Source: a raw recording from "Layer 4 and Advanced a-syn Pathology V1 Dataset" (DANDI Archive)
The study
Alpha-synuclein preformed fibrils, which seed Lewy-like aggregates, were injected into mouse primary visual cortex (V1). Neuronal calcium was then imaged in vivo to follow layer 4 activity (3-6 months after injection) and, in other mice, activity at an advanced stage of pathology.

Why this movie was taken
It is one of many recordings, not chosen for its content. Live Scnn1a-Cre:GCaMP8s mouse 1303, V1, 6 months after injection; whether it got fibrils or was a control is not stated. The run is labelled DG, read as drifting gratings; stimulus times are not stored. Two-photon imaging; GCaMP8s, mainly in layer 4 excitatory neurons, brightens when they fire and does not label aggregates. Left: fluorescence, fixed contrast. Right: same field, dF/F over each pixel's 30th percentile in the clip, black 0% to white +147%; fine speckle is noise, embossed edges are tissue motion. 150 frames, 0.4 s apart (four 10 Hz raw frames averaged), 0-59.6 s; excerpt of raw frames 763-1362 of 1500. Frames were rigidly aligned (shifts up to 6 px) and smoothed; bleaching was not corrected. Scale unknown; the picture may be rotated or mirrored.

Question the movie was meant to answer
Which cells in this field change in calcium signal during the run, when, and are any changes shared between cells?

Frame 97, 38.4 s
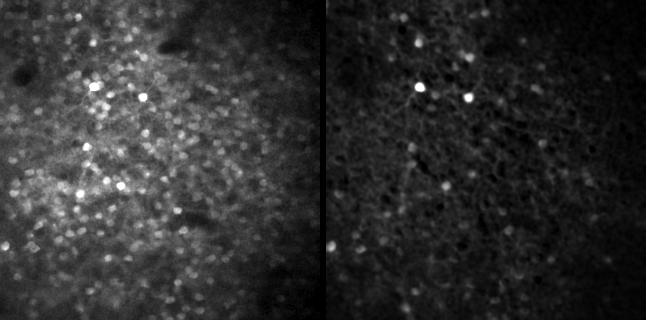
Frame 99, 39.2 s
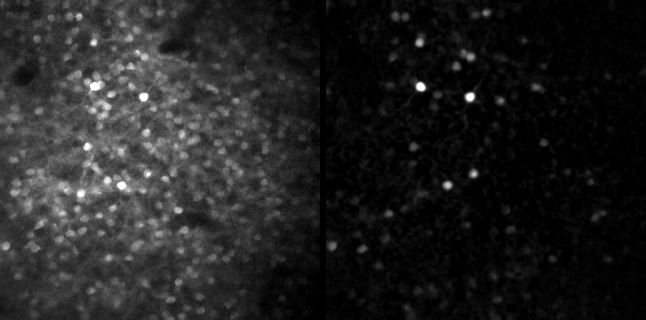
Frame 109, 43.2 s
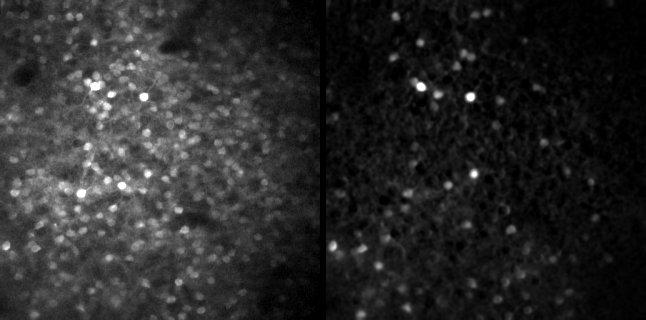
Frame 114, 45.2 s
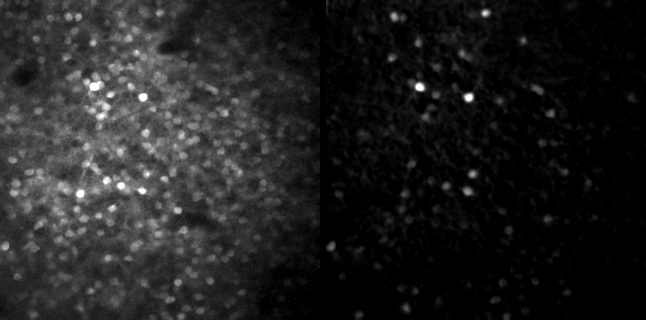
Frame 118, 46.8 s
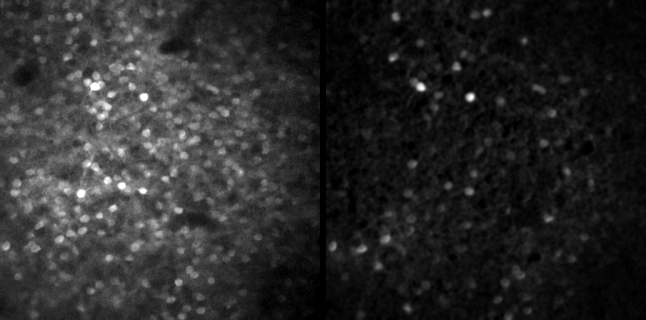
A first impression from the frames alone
The strongest neuron of the first half goes dark, below its surroundings, once the later groups take over. Frames: this soma is the most prominent cell at several times up to about 29 s. At the same position a dark spot appears at 38.4 s, again near 47.6-49.2 s, and clearly from 50.8 s to the end. At 58.4-59.6 s the image is sharp and most other silent somata are no longer dark, but this one still stands out. The notes follow it as a leader and later describe dark somata only in general, without linking the two. Inference: it may have stopped firing for tens of seconds, through adaptation, inhibition recruited by the later ensemble, or a change in drive. A plain baseline effect is possible, because its 30th percentile includes much early activity. A slow focal shift is another possibility.

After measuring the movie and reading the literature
A bright neuron quietens but never goes dark
One visual-cortex neuron, out of 296 measured, lost more of its average calcium signal than any other after about 37 seconds, but it stayed at least 1.6 times as bright as its surroundings and fell to the level it showed in another run, so the "dark" spot is made by the way the rise-above-baseline panel is calculated.

The first reader saw the most prominent neuron of the first half turn into a hole. Two separate things were seen.

First, the cell's signal does fall. It is one cell of 296, in one clip. Dark-subtracted fluorescence averages 1349 in the first 30 s and 977 in the last 10 s; its late/early ratio, 0.75, is the lowest, against a median of 1.09. Only 2 of 296 fall below 0.8, while 138 rise above 1.1. The best single step is at 37.2 s. A stricter test, asking whether late and early values separate cleanly, narrowly fails.

Second, it never goes dark. Raw fluorescence stays at least 1.63 times its surroundings. The hole is in the dF/F panel: a 30th-percentile baseline from a mostly active minute lies above the cell's rest, while neuropil brightens around it. This is general: at 50-54 s, 132 of 296 somata are dark in dF/F, and 132 of 132 are brighter than their rings in the raw image.

Its late level looks like ordinary rest. In the same mouse's spontaneous run the cell has median 940, against 941 late here; soma-to-ring ratio is 1.59 in both that run and the last 10 s, against 2.53 early. Gain varies between cells across runs, so the match is approximate.

The cause is untested, because stimulus times, behaviour and an axial stack are missing. A 4.0 s rhythm occurs in 5 of 5 gratings runs and not in the spontaneous run, so I infer it is the stimulus. The target follows it in every five-cycle window starting up to cycle 8 and in neither of the last two. But locking weakens across the field, from 140 to 51 of 296 cells, so this is not special to the target. Population patterns change at about 32-36 s, yet the best single population step is 46.8 s; the timing is only loosely shared.

One measurement favours loss of focus: pulse size and corrected level shrink almost equally, 0.54 and 0.59. Against it, 15 of 15 other somata within 35 px do not dim. I keep a change in the cell's activity at about 65% and local focal drift at 15%. Inhibition by the later cells lacks support: negative correlations disappear in 3 of 3 once slow trends are removed, although that also hides slow inhibition.

State-dependent gains and losses of single V1 neurons are known, as is adaptation. No source paper was found. Nothing here bears on alpha-synuclein. What remains is a caution about reading dark dF/F somata as suppressed.

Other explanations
1. Local focal drift (~15%, raised after the check). For: amplitude and level scale together (0.54, 0.59); a process touching the cell at (99,170) also dims (0.925), though blur from the target could do this; whole-field structure correlation with the early reference falls from 0.98 to 0.95. Against: 15 of 15 other detected somata within 35 px do not dim (1.04-1.46); lateral shifts stay below 0.6 px. No stack, so not excluded.

2. Cell-specific adaptation as sole cause (~10%). For: nine cycles of response come first. Against: no decline over the first seven cycles. The partner at (57,200), high-pass r=0.73, steps down earlier (30.4 s) and recovers at 50-55 s: 1096, 804, 750, 1141, 814.

3. Inhibition by the later row cells (~5%). For: raw r -0.51 to -0.69 with 3 of 3 row cells. Against: 0.01, 0.09 and -0.11 after removing slow trends, 3 of 3 inside the null. Row cells are clipped in 5-19 frames, and slow inhibition would be removed with the trend, so this is weak evidence.

4. Display only, no change in the cell (~3%). Against: raw falls 25%.

5. Bleaching (<2%). Against: median soma rises 9%.

6. Fibril pathology: untestable; treatment unknown, aggregates unlabelled.

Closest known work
Nearest: PMC5030095 (opened in passages). Two-photon imaging of V1 layers 2/3 and 4: locomotion raises many excitatory cells during visual stimulation, and about 10% of layer 2/3 excitatory neurons decrease in darkness; layer 4 resembles layer 2/3. Same: activity of single cells moves up or down with state. Differs: running measured, many trials; here there is no behaviour record.

PMC5289925 (opened in passages): locomotion correlations of V1 excitatory cells range from -0.30 to 0.81. Differs: measured behaviour, repeated sessions.

PMC3789212 (opened in passages): contrast adaptation of mouse V1 neurons to gratings, electrophysiology. Differs: controlled adaptors.

PMC8643497 (opened in passages): fibril-seeded mice show raised activity and synchrony in layer 2/3 somatosensory cortex. Differs: group-level hyperactivity, other area and layer.

PMC6971207 (abstract only, not opened): layer 4 imaging over multi-day grating familiarity.

Left as new: nothing general; only the description of one cell in one clip.

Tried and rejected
Antagonism with the row cells: raw only, gone in 3 of 3 after removing slow trends. Bleaching: rejected. Lock loss as special to this cell: rejected, it is field-wide (140 to 51 of 296). A shared switch at exactly 36 s: not upheld, the best population step is 46.8 s. Amplitude-against-level test for focus: does not exclude focus loss (0.54, 0.59). Strict step test: target narrowly fails (0.96). The other same-mouse gratings run looks like a different field.

Data handling: frame averaging (0.4 s) and rigid alignment are unlikely to create a 25% sustained fall; the fixed contrast clips early peaks and so shrinks it; the per-pixel 30th percentile within this one-minute excerpt creates the dark spot. The excerpt could also make a temporary lull look like an end state, as nothing after 59.6 s is available.

